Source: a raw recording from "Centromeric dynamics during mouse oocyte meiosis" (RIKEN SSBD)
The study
The dataset holds confocal time-lapses of mouse oocytes in meiosis, on SUMO, PIAS ligases, Sgo2 and PP2A at centromeres, and on centromeric cohesion.

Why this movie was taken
It is one of several recordings of a two-tag kinetochore reporter, mEGFP-Rec8f(nc)-mCherry-CENP-C. By its name, the Rec8 fragment joining the tags is non-cleavable; companion movies use a cleavable fragment, so this set is presumably the control. CENP-C places the reporter at kinetochores; if the linker were cut, mEGFP would be separated from mCherry-CENP-C. Left: fluorescence, mEGFP green and mCherry magenta (overlap looks white); this colour assignment is probable, as the archive's key seems copied from another set. Maximum projection of 5 planes 3.9 µm apart, so depth is lost and spots between planes may look dim. Right: transmitted light, middle plane only. Field 35 µm, 0.138 µm per pixel; 193 frames, about 2 min apart, 0 to 383.1 min from the start of recording. The meiotic stage at the start and any treatment are not recorded. Whole-field jumps are probably re-centring. Images are smoothed, gamma 0.8, fixed contrast per channel, bleaching uncorrected. The recording was not chosen for what it shows and may be uneventful.

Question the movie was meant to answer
How do the positions and the green and magenta signals of the kinetochore spots behave over time with this linker?

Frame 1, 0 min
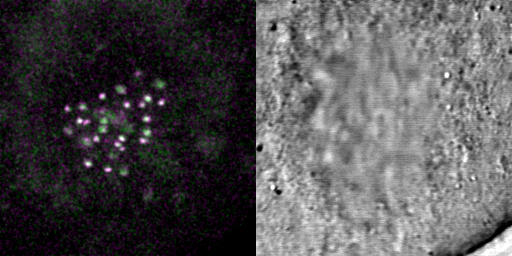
This mouse oocyte carries a sensor for separase, the protease that cuts the cohesin subunit Rec8. In meiosis I, 20 bivalents are held together by Rec8 cohesin on the chromosome arms. Sister kinetochores act as one unit, so a bivalent presents two kinetochore sites, 40 per cell. From other work, the APC/C frees separase at anaphase I; it cuts arm Rec8 so homologues part, while Sgo2-PP2A keeps centromeric Rec8 dephosphorylated and resistant until meiosis II. CENP-C anchors the reporter at kinetochores: cutting the Rec8 fragment would release mEGFP and leave mCherry behind. With the presumably non-cleavable fragment, both tags should stay together even through anaphase, so this control would show how much mEGFP is lost by bleaching or exchange alone.

At present the linker appears largely intact, since most of the roughly 30 resolvable kinetochores carry both tags. Tag balance varies between spots, which focus and depth could explain. The kinetochores are spread through about 13 µm, with neither a tight plate nor two separated sets. They lie in a smooth, granule-poor zone without a visible nuclear envelope or nucleolus, with the cell edge nearby. That fits an oocyte after nuclear envelope breakdown, probably in prometaphase or metaphase I with a spindle excluding organelles, though the stage is unconfirmed.

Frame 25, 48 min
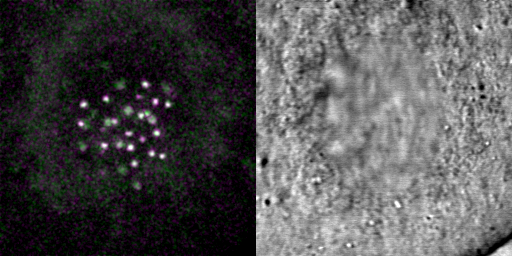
The bivalents stay engaged without reaching a tight plate or segregating, which favours prometaphase I, though a metaphase spindle seen obliquely could look similar in projection. The kinetochores change their relative arrangement throughout, and brief rows form and dissolve, yet the cluster still spans about 13 µm. Microtubule pulling and pushing probably drive this reshuffling as attachments are made and corrected, but individual kinetochores cannot be followed securely at this spacing.

The organelle-poor zone around them persists, and its faint lengthwise streaks could be spindle fibres. A weak haze of signal surrounds it, perhaps unbound reporter or autofluorescence in the organelle-rich cytoplasm.

Most clear kinetochores still carry both mEGFP and mCherry-CENP-C, with no progressive shift toward mCherry alone, so no linker cutting is evident. That cannot yet test cleavage resistance: without homologue separation, there is no sign that separase has been activated. What this interval provides is a pre-anaphase baseline, with bleaching and exchange causing no obvious selective loss of mEGFP.

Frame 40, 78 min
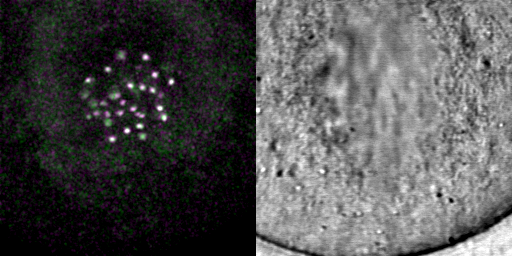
The bivalents remain in a prolonged pre-anaphase state: their kinetochores keep exchanging neighbours, yet still fill a region about 12 µm across, with no clear gap between two sets. Arcs and short rows form and dissolve within minutes, consistent with microtubules repeatedly pulling and repositioning bivalents. The cluster's small shifts roughly follow those of the cell edge, so they are not evidence of spindle migration.

The lengthwise streaks in the organelle-poor zone are now easier to see. They may be aligned spindle fibres, perhaps reflecting a more ordered spindle, although focus alone could sharpen them. If they mark the spindle axis, the kinetochores spread along it as much as across it, which fits stretched or still-unaligned bivalents better than a compact metaphase plate. The structure at the zone's border persists, but its contrast comes and goes, probably with focus.

Most kinetochores still carry both tags, with no cumulative loss of mEGFP. This extends the baseline, but separase resistance remains untested.

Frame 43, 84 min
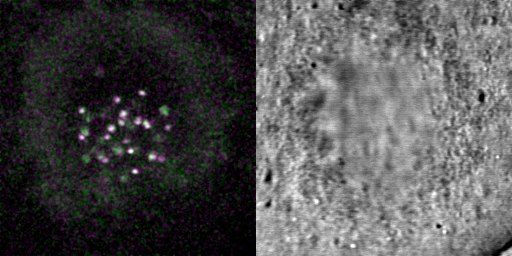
The bivalents keep being rearranged without segregating. The kinetochores change neighbours at every time point, but the main group still spans about 12 µm with no sustained gap. They shift together with the organelle-poor zone and the cell edge, so this is movement of the whole oocyte in the field, not chromosome transport.

That shift brings the zone's inner end into view, capped by granular cytoplasm. Most kinetochores lie in its cell-edge-facing part, and the haze surrounds the zone, fitting organelles excluded by a spindle. The off-centre grouping could be incomplete congression, but a tilted spindle would look similar.

One faint, mCherry-dominated spot lies about 4 µm beyond the group, toward the inner end. It may be an outlying kinetochore partly out of focus, but seen only at the last time point, it shows neither poleward movement nor linker cutting. Most clear kinetochores retain both tags; fluctuating brightness and tag balance show no cumulative mEGFP loss. Separase resistance remains untested.

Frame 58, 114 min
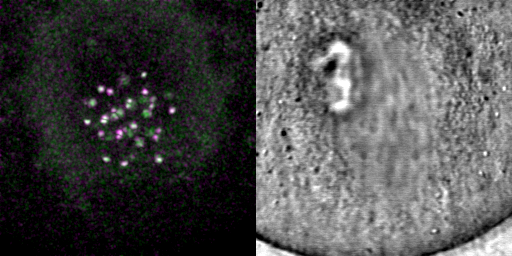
The bivalents are still held together and still being repositioned, with no sign of anaphase after nearly two hours. Their kinetochores change neighbours at every time point, some forming close pairs or short rows, yet the group stays about 12 µm across in both directions and opens no lasting gap. Microtubule forces are probably still working against intact arm cohesion.

The organelle-poor zone now looks more like a spindle: it is elongated, roughly twice as long as wide, with lengthwise streaks and a tapering inner end. The kinetochores span its width and occupy its middle to edge-facing part, so they seem less off-centre than I suggested earlier.

The refractile structure on the zone's flank keeps its zigzag shape and gathers no distinct reporter signal, so it is probably not chromosomes. In sibling oocytes of this set similar textures beside the spindle can sharpen into a round bright droplet, so this is probably a refractile droplet out of focus, perhaps oil left by injection; its contrast varies with focus.

The faint outlier is not clearly re-found. Most clear kinetochores retain both tags, leaning either way without cumulative mEGFP loss, so separase resistance remains untested.

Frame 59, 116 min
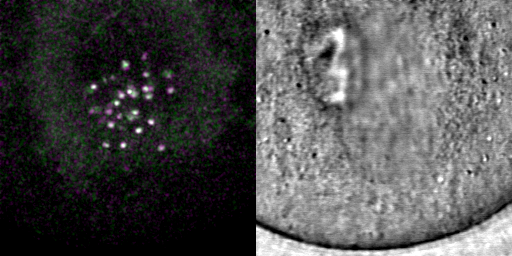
The bivalents remain unsegregated, and most of the change over these two minutes is movement of the whole oocyte. The outermost kinetochores, the refractile structure on the spindle flank and the cell edge all shift inward by roughly 1.5-2 µm, so this is not chromosome transport. Allowing for that shift, the kinetochores nearest the cell edge keep much the same spacing, while those in the middle are harder to match. The group still spans about 11-13 µm without a gap, so no anaphase has begun.

Fewer kinetochores stand out, and a pair on one flank has faded while a formerly blurred one at the inner side is now bright with both tags. Such opposite changes fit tilting or a focus change better than gain or loss of CENP-C reporter.

Most clear kinetochores look balanced between mEGFP and mCherry, with fewer strongly mCherry-leaning than before. Separase cutting would not readily restore mEGFP, so the earlier imbalance was probably depth or noise. Resistance to separase remains untested.

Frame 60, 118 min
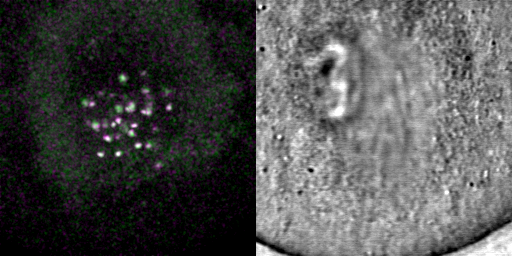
The oocyte still has not entered anaphase, and its bivalents continue to be adjusted locally on the spindle. The oocyte shifts back toward its edge by about 2 µm, carrying kinetochores, refractile structure and cell edge together and largely reversing the last displacement.

Against that shared shift, most outer kinetochores keep their layout. Two neighbours at the edge-facing side lag together, ending nearly 1 µm deeper into the cell relative to the rest with their spacing unchanged. They may be pulled by the same fibre bundle, or tilt may have moved them in projection. The group still spans about 11-13 µm without a gap.

Lengthwise streaks within the spindle region sharpen, consistent with bundled microtubules, though the focus has probably changed too, so this is not evidence of new assembly.

Several kinetochores now lean toward mEGFP, while one at the edge-facing margin dims and leans toward mCherry. These mixed changes fit depth and noise rather than linker cutting; separase resistance remains untested.

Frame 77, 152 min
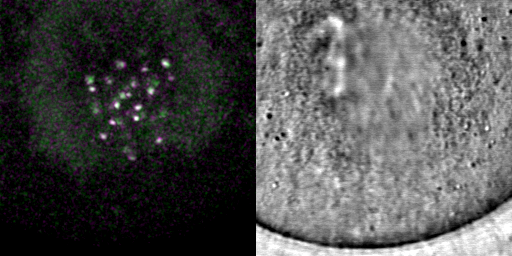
The bivalents remain unsegregated and are still being reshuffled by microtubule forces, probably with arm cohesion intact. At 128 min many kinetochores briefly fell into two neat rows across the spindle, about 2.5 µm apart, as bioriented bivalents viewed from the side might; other kinetochores lay beyond both rows, and within a few minutes the rows had loosened without moving apart. Around 136-140 min two or three kinetochores formed a row about 3 µm from the main group, toward the cell edge. By 146 min that gap had largely closed, and most kinetochores still fall within about 11-13 µm. So few kinetochores, with no matching set moving the other way, suggests one or two imperfectly aligned bivalents rather than anaphase.

The spindle has not visibly migrated: the oocyte shifts inward by about 3 µm, but the kinetochore group stays roughly 19-20 µm from the cell edge.

The haze makes a collar around the spindle zone and fades well short of the cell edge. Freely diffusing reporter should spread more evenly, so autofluorescent organelles now seem likelier, perhaps mitochondria, which encircle the meiosis I spindle in other mouse oocytes (PMC6959240).

Most clear kinetochores keep both tags, so the baseline is unchanged and separase resistance remains untested.

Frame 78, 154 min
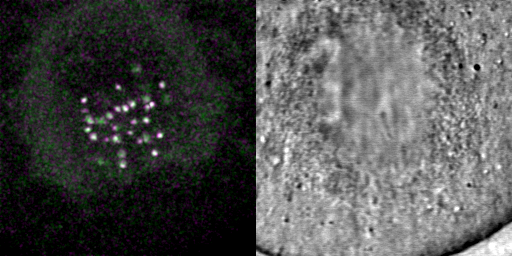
The bivalents are still unsegregated and their kinetochores happen to lie closer together than two minutes ago: about 20 of 30 distinguishable kinetochores fall in a band about 6 µm deep and 11 µm wide, lying across the spindle streaks. Several sit in a short row on its inner side. Co-oriented sister kinetochores on stretched, bioriented bivalents could produce such a band, with arm cohesion resisting opposing pulls. Kinetochores were bunched just as closely at 128 min and then spread out again, however, and others still lie beyond both sides now, so this is probably ordinary reshuffling rather than a step in alignment.

The whole oocyte moves toward its edge by about 3 µm, carrying the refractile structure, the spindle zone and, on average, the kinetochores. Those nearest the edge advance only about 1 µm, so in cell terms they end closer to the others. Because more kinetochores and different granules are now sharp, a tilt or focus change could explain much of this apparent compaction.

Most clear kinetochores carry both tags; isolated imbalances show no general mEGFP loss, and separase resistance remains untested.

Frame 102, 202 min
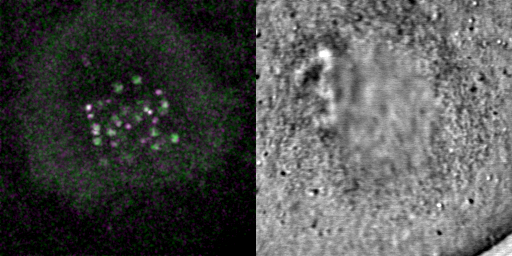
The bivalents are still unsegregated after nearly three and a half hours, and their kinetochores keep being rearranged on the spindle. By 170-178 min they again filled about 11-14 µm along the spindle axis, with no gap between two sets, and they fill about 11 µm now. In other mouse oocytes metaphase I comes about 6 h and anaphase I about 8 h after nuclear envelope breakdown (PMC12436617), so this wait could be normal.

The organelle collar has evened out around the spindle. In the first hour and a half its haze was clearly brighter on the flank with the refractile structure; over this interval both flanks have become equally bright. That would fit mitochondria gathering all round the spindle, though a slow tilt could also bring the second flank into the imaged planes.

The spindle shows no clear migration, staying roughly 20 µm from the cell edge. The refractile flank structure persists without distinct reporter signal.

Many kinetochores lean toward mEGFP at this time point, although they leaned toward mCherry as a group at both 194 and 200 min. Most mEGFP-leaning spots are also blurred, so focus, perhaps an axial offset between channels, could explain a balance that flips from one time point to the next. Cutting would produce a lasting shift toward mCherry, and resistance to separase remains untested.

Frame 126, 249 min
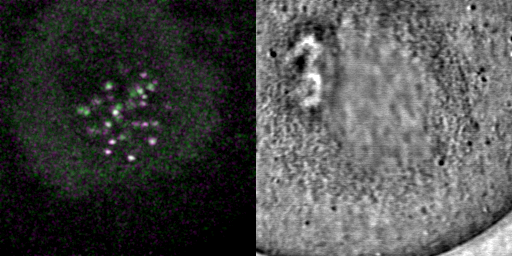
The bivalents are still unsegregated after more than four hours, but their kinetochores are slowly drawing together along the spindle. From frame to frame the group still swings by a micrometre or more, and short rows come and go, yet its average length along the axis is now about 12 µm, against about 13.5 µm in the first 48 minutes. Gradual congression toward the spindle equator would do this; a spindle tilting out of the image plane would shorten it too. No gap opens between two sets, so homologues are probably still joined by arm cohesin, with the APC/C yet to release separase.

The elongated, streaked spindle zone persists, its granular border and organelle collar intact. The kinetochore group stays roughly 20 µm from the cell edge as both shift in the field, so there is no evident spindle migration.

The widespread lean toward mEGFP at 202 min was gone at the next time point, several kinetochores leaned toward mCherry around 225 min, and the balance is mixed now. Such quick reversals favour focus and noise over bleaching or cutting, and resistance to separase remains untested.

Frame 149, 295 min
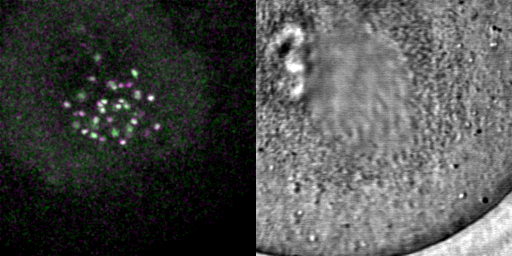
The bivalents remain unsegregated after almost five hours, and their kinetochores are still being reshuffled on the spindle. The kinetochore group swings between about 9 and 12 µm along the spindle axis, and its average length continues to shorten slowly. A loose row stood apart on the inner side at 287 min, but by 295 min intervening kinetochores filled that gap, so it was not homologue separation. One kinetochore came to lie about 3 µm toward the inner pole from about 291 min, probably on a stretched or poorly aligned bivalent. More kinetochores are distinct now, about 30-35 of the expected 40.

The spindle is beginning to turn within the cell: its streaks, which ran toward the cell edge almost without change for the first 200 minutes, now lean by roughly 10-15° on average, while the refractile structure keeps its orientation. The zone also looks stouter than the roughly 2:1 outline I described earlier, with streaks curving toward its edge-facing end; bowed fibres in a barrel-shaped spindle or some tilt could produce that. The kinetochore group stays about 20 µm from the cell edge, so there is no evident migration.

Most clear kinetochores still carry both tags. Without anaphase, separase resistance remains untested.

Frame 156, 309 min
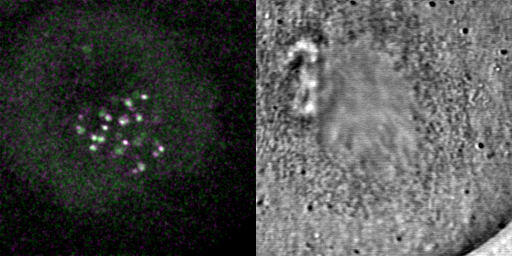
The bivalents remain unsegregated after more than five hours, so homologues are probably still joined by arm cohesin and separase is still held inactive. Their kinetochores change neighbours throughout and briefly spread more loosely around 303-307 min. The main group still spans only about 10-11 µm each way, with no two sets moving apart. It stays close to 20 µm from the cell edge, so there is no evident spindle migration.

Only about 20-25 kinetochores are distinct now, fewer than at 295 min. Several lie about 1 µm apart in pairs; these could be sites on different bivalents that happen to overlap in projection. Granules and the refractile structure change contrast too, so refocusing or tilt explains the missing kinetochores better than reporter loss.

A dim, mEGFP-leaning spot appears near the inner end of the spindle, about 9 µm from the group. It is not the outlying kinetochore of 295 min: a faint spot already lay beyond that outlier then, about 12 µm from the middle of the group, as this one does now. Holding that distance so far from the bivalents suggests an autofluorescent or pole-associated body rather than a kinetochore.

Most clear kinetochores keep both tags; separase resistance remains untested.

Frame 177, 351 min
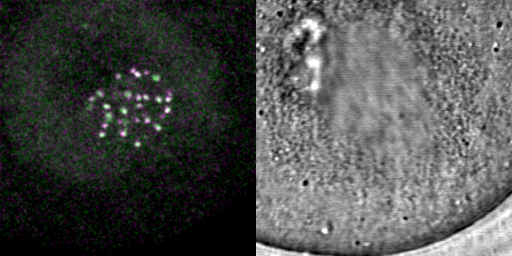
The bivalents are still unsegregated nearly six hours in, so separase is probably still held inactive and arm cohesion intact. Microtubule forces keep rearranging their kinetochores into short rows. Now about five lie across the middle and another five along the inner side, roughly 2 µm away, with no matching set moving toward the other pole. The group still spans about 10-11 µm each way, roughly 20 µm from the cell edge.

The spindle has turned further within the cell. Its streaks and the long axis of the organelle-poor zone now lean by roughly 25° from their direction in the first 200 minutes, while the refractile structure keeps its orientation, so this is not rotation of the whole oocyte in the field. Actin-dependent forces and the surrounding mitochondria position the meiosis I spindle in other mouse oocytes (PMC6959240), and might reorient it here. The zone looked about twice as long as wide again around 343 min, so its stouter outline at 295 min was probably tilt rather than lasting remodelling.

The dim spot near the inner end recurs at 323 and 331 min, and very faintly now, holding its place at that end, as expected of a pole-associated or autofluorescent body.

About 30 kinetochores are distinct again, which supports refocusing over reporter loss. Most carry both tags; separase resistance remains untested.

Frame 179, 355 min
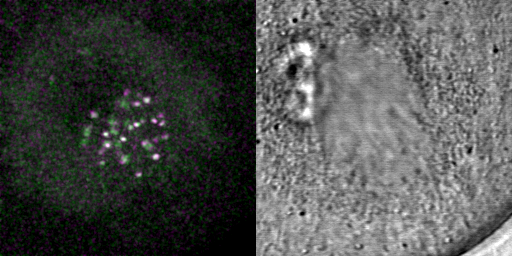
The bivalents remain unsegregated, and no anaphase movement begins in these four minutes. Their kinetochores closed up along the spindle axis to about 8 µm at 353 min, then spread back to about 11 µm by 355 min, still without two separating sets. Such a brief narrowing could be bivalents shifting under microtubule forces, but the refractile flank structure also shortened and lengthened, so tilt or refocusing is a strong alternative.

The spindle zone looks stouter again, with its streaks fanning toward the edge-facing end. This recurrence within minutes supports changing orientation over a lasting change in spindle shape. The kinetochores, zone and cell edge shift together by roughly 3-3.5 µm, so there is no evident spindle migration.

A few kinetochores along one flank are now blurred and lean toward mEGFP, while some elsewhere lean toward mCherry. These opposing, focus-linked changes are not evidence of linker cutting, and separase resistance remains untested.

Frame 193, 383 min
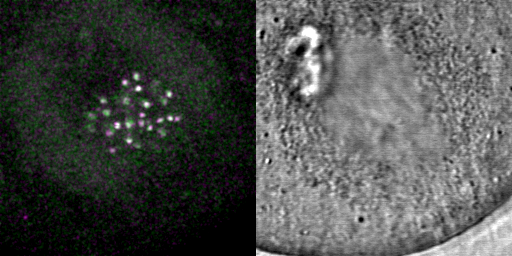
The recording ends with the oocyte still before anaphase: over the last 28 minutes microtubule forces kept repositioning the bivalents, but no two kinetochore sets moved apart. The group now averages about 10.5 µm along the spindle, down from about 13.5 µm at the start, and 11-12 µm across. That slow shortening suggests bivalents gathering toward the equator, unless tilt produces it. Spindle streaks persist, turned by nearly 30° from their early direction, and the middle of the group lies about 19 µm from the cell edge, against nearly 21 µm at first, so any migration is slight. In other mouse oocytes anaphase I comes about 8 h after nuclear envelope breakdown (PMC12436617), so without a known start this 6.4-hour wait could be normal or delayed.

An mCherry-only spot, glimpsed at 339 min, recurs in the cytoplasm between 357 and 383 min, roughly 20 µm from the kinetochores. A sibling oocyte with the same non-cleavable reporter carries several such spots, so this is probably a reporter aggregate or degradative compartment, rather than a kinetochore with a cut linker.

About 25-30 kinetochores remain distinct, most with both tags. Both tags dimmed slightly over the recording, by roughly 10-15%, with no selective loss of mEGFP. This supports linker stability before anaphase. Without homologue separation, separase activation was never shown, so resistance to cleavage remains untested in this oocyte.

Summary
In meiosis I, Rec8 cohesin on the chromosome arms holds homologues together while spindle microtubules pull on their kinetochores; from other work, separase cuts it once the APC/C is active. This oocyte stayed before that step for all 383 minutes, probably in prometaphase or metaphase I, although the stage is unconfirmed.

Kinetochores kept changing neighbours, probably as microtubules repositioned the bivalents. Rows and bands came and went, as at 128 and 154 min, but beneath this reshuffling the group slowly shortened along the spindle axis, from an average of about 13.5 µm in the first 48 min to about 12 µm by 202-249 min and 10.5 µm at the end. It narrowed less across the spindle. Gradual congression would do this; progressive tilt could contribute. By 114 min the organelle-poor zone looked elongated and streaked, as expected of a spindle. From about 200 min its axis turned within the cell, by nearly 30° at the end. The group's distance from the cell edge fell only from nearly 21 to about 19 µm, so migration was slight at most. No two sets separated, so arm cohesion was probably intact throughout.

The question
The movie answers this partly. Kinetochores rearranged locally and drew slightly together but never segregated, and most clear ones kept both mEGFP and mCherry-CENP-C from 0 to 383 min. The overall ratio of mEGFP to mCherry stayed near its starting value, scattering by about 7% between time points and rising by about 5% overall; the lean toward mEGFP at 202 min was gone two minutes later. Both tags dimmed slightly, by roughly 10-15%, with no selective loss of mEGFP. The readout can detect cutting: in a sibling with the cleavable linker, this ratio fell by about half within roughly 15 min as its kinetochores parted. In another sibling with the non-cleavable linker, both tags stayed together through a division that formed a polar body. This oocyte supports linker stability before anaphase but, never having divided, does not itself test resistance to cleavage.

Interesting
1. The oocyte showed no anaphase in 6.4 hours. Other mouse oocytes reach anaphase I about 8 h after nuclear envelope breakdown (PMC12436617), so this could be normal waiting, but checkpoint delay, drug arrest or imaging stress are not excluded. The lack of anaphase is clear; the cause is unknown. Timing from nuclear envelope breakdown, a securin or cyclin B reporter, checkpoint inhibition and unimaged siblings would distinguish these.

2. A weak haze formed a collar around the spindle, at first brighter on one flank and even on both by about 190 min. Mitochondria encircle the spindle in other mouse oocytes (PMC6959240), so this may be their autofluorescence; a mitochondrial dye and an uninjected oocyte would test it. The refractile zigzag structure beside the spindle resembles textures that sharpen into a round droplet in a sibling, so it is probably a droplet out of focus; an oil or lipid dye would test that. As the spindle turned, the kinetochore group's distance from it grew from about 7.5 to 14 µm.

3. An mCherry-only spot recurred in peripheral cytoplasm from 339 to 383 min, and a sibling with the same reporter carries several. It could be aggregated or partly degraded reporter, since mCherry withstands acidic, proteolytic compartments better than mEGFP. Confidence is low; a lysosome dye and single-tag controls would test it.

